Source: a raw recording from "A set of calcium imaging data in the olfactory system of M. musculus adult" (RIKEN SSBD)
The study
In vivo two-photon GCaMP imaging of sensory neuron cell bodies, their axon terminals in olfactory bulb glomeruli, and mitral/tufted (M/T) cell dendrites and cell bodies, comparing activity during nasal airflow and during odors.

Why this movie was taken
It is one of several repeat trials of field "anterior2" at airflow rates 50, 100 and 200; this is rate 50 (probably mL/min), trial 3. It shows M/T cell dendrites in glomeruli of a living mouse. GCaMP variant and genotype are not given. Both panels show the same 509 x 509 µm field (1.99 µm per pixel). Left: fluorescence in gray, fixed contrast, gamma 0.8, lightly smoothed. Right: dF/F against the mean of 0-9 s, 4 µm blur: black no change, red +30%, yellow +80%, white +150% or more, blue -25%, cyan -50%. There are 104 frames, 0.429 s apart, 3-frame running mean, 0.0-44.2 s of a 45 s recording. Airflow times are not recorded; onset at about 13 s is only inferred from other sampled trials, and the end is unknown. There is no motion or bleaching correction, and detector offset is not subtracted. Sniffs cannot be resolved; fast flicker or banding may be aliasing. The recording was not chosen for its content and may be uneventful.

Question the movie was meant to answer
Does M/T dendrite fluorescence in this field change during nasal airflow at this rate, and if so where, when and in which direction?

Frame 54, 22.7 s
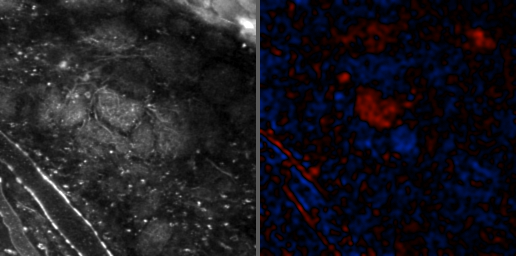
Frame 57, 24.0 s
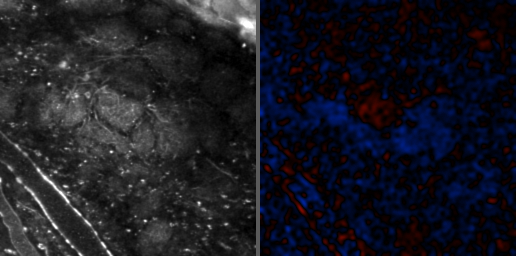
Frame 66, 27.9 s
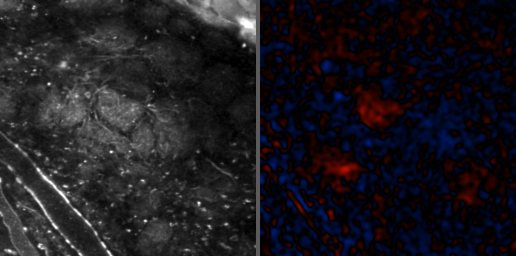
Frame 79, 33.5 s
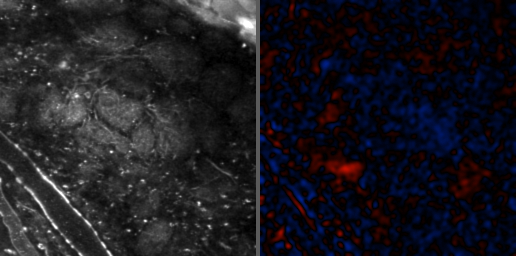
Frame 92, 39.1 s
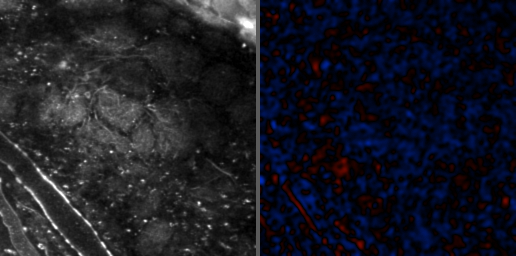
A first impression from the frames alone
Slow, repeatedly renewed activity begins after airflow has probably ended. Dendritic calcium rises from about 26 s, averages about 28% over its core near 32 s and fades in steps to about 38 s. This lasts several times longer than the main burst, so entry must be renewed. The notes report the same timing in every repeat trial examined, so it is probably locked to the stimulus sequence. Offset input, rebound from inhibition, or feedback from other brain areas could produce it.

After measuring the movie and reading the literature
Dendrites light up after the airflow stops
In one mouse's smell centre, one small patch of output-cell dendrites gives a brief burst when air starts flowing through the nose and then lights up again slowly more than ten seconds later, apparently after the airflow has stopped, in all six recordings checked.

The experiment that would settle this finding, changing airflow duration, is absent, and no valve or breathing record exists. What follows is a repeatable event with an inferred cause.

Most glomeruli here burst at 13.3-13.7 s, briefly at rate 50 and for about ten seconds at rate 200. A small dim patch between the glomerular cluster and the vessels joins that burst, falls slightly below its starting level, and from about 26 s rises slowly again to about 40% near 32 s, staying above half-height to 36 s. With the region drawn on another trial, the late change exceeds all 600 same-shaped regions elsewhere in 5 of 6 movies; in the sixth, 200_4, 1.3% of regions match it. Shift is at most a quarter pixel in the main movie, vessel and neuropil controls show no hump, and the running mean is far too short to create it.

Had airflow ended? In the rate-50 movies nothing shows it. In all three movies at rates 100 and 200, the sustained field activity collapses with a half-fall at 24.0-24.45 s. Assuming this is airflow off and the pulse length is shared, the hump follows by a few seconds. It starts at 26.2-27.5 s at rate 50 and 28.3-28.7 s at 100 and 200. An off-response is the best explanation, about 60%. A 13 s delayed onset response, or lingering odour, humidity or temperature after flow stops, remains open.

The long duration points to continuing calcium entry, since the same patch's burst decays to 1/e in about 1.3 s. "Repeatedly renewed" is only weakly supported: stepping is clear in two of six movies, and steps do not align between trials.

Rebound from inhibition, one of the reader's ideas, came out mostly against. At rate 50 the apparent link between suppression and later rise nearly disappears when the two patches are removed (0.9% against 0.3%); some remains at 100 and 200. The patch is barely suppressed at 50 and 100, not suppressed at 200, and a suppressed neighbour does not rebound. Nor does the hump grow with flow. A fainter second patch passes the same test in only 4 of 6 movies.

The nearest opened work is PMC3578271, which shows odour OFF responses in juxtaglomerular neurons with a duration control; PMC4219419 notes occasional mitral-cell off-responses to odours. What may be new is such a response to airflow alone in M/T dendrites, in one field of one mouse. Iwata et al. 2017, the likely source, and Wu et al. 2017 could not be read and may already show it.

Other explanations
1) Very slow response to airflow ONSET, about 13 s delay: not separable from offset at a fixed duration. Hump start differs by about 2 s between rates, which neither favours nor excludes it. About 15%.
2) Residual or delayed odour, humidity or temperature change, or exhaled/retronasal air after flow stops, acting on few receptors: fits a slow plateau that does not grow with flow rate; untested. About 15%.
3) Change of breathing or arousal after flow, acting centrally: untested. About 6%; could coexist with offset.
4) Motion, focus, vessel or blood-flow artefact: shifts are small, vessel lumen shows no hump, and vessel darkening at 17-24 s is stronger at 100/200 while the hump is largest at 50. About 3%.
5) Spontaneous event: same place and time in 6 of 6 movies argues against it; brief spontaneous flashes exist elsewhere (7.3 s). About 1%.

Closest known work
Nearest opened: PMC3578271: juxtaglomerular neurons with calcium OFF responses to odour offset, confirmed by varying odour duration. Same: calcium rise after stimulus end. Differs: odour rather than airflow, interneuron somata rather than M/T dendrites, and it has the duration control missing here.
PMC4219419 (opened): mitral cells occasionally show off-responses to odours, citing Davison and Katz 2007 and Kato 2012. Same cell class; differs in odour and somata.
PMC8059884 (opened): glutamate input to M/T dendrites can return slowly to baseline after odour; suppressed calcium nearly always accompanies suppressed glutamate; no airflow-offset response in passages read.
PMC13116878 (opened): summarises airflow responses, OSN axons in about 50% and mitral dendrites in 80% of glomeruli, citing Iwata 2017.
PMC12506969 (opened): airflow discrimination; no off-response in passages read.
PMC3027679 (opened) and PMC4585128 (opened): no matching passage.
Not readable: Iwata 2017; Wu et al. 2017; Patterson et al. 2013 odour afterimage, recalled from memory.
Left as possibly new: a slow, patch-specific late response in M/T dendrites with airflow alone.

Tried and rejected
Late-minus-flow null: discriminates at rate 50 only; replaced by late-minus-pre-onset. Suppression-to-rebound enrichment: at rate 50 carried almost wholly by the two patches themselves. Threshold onset at rate 200 of 30-31 s was late because flow-period scatter set the threshold; local-ring onset of 23-24 s was early because the ring collapses then; replaced by the common pre-onset criterion. Step-noise test in a check was contaminated by the burst edge; redone in a check. Core and right-patch fluctuations correlate inconsistently (-0.23 to 0.57), against a shared pulsed drive. Right patch by the raw 3 SD criterion gives scattered onsets (27.9-32.2 s, none in 50_4). Steepest field fall at rate 50 is unaligned (24.0, 22.3, 21.9 s), so no offset mark. My dF/F colour decode is approximate; the gray panel gives the same shape at about twice the amplitude. A check map with an additive denominator discarded. Movie 100_2 not opened (limit of 5).

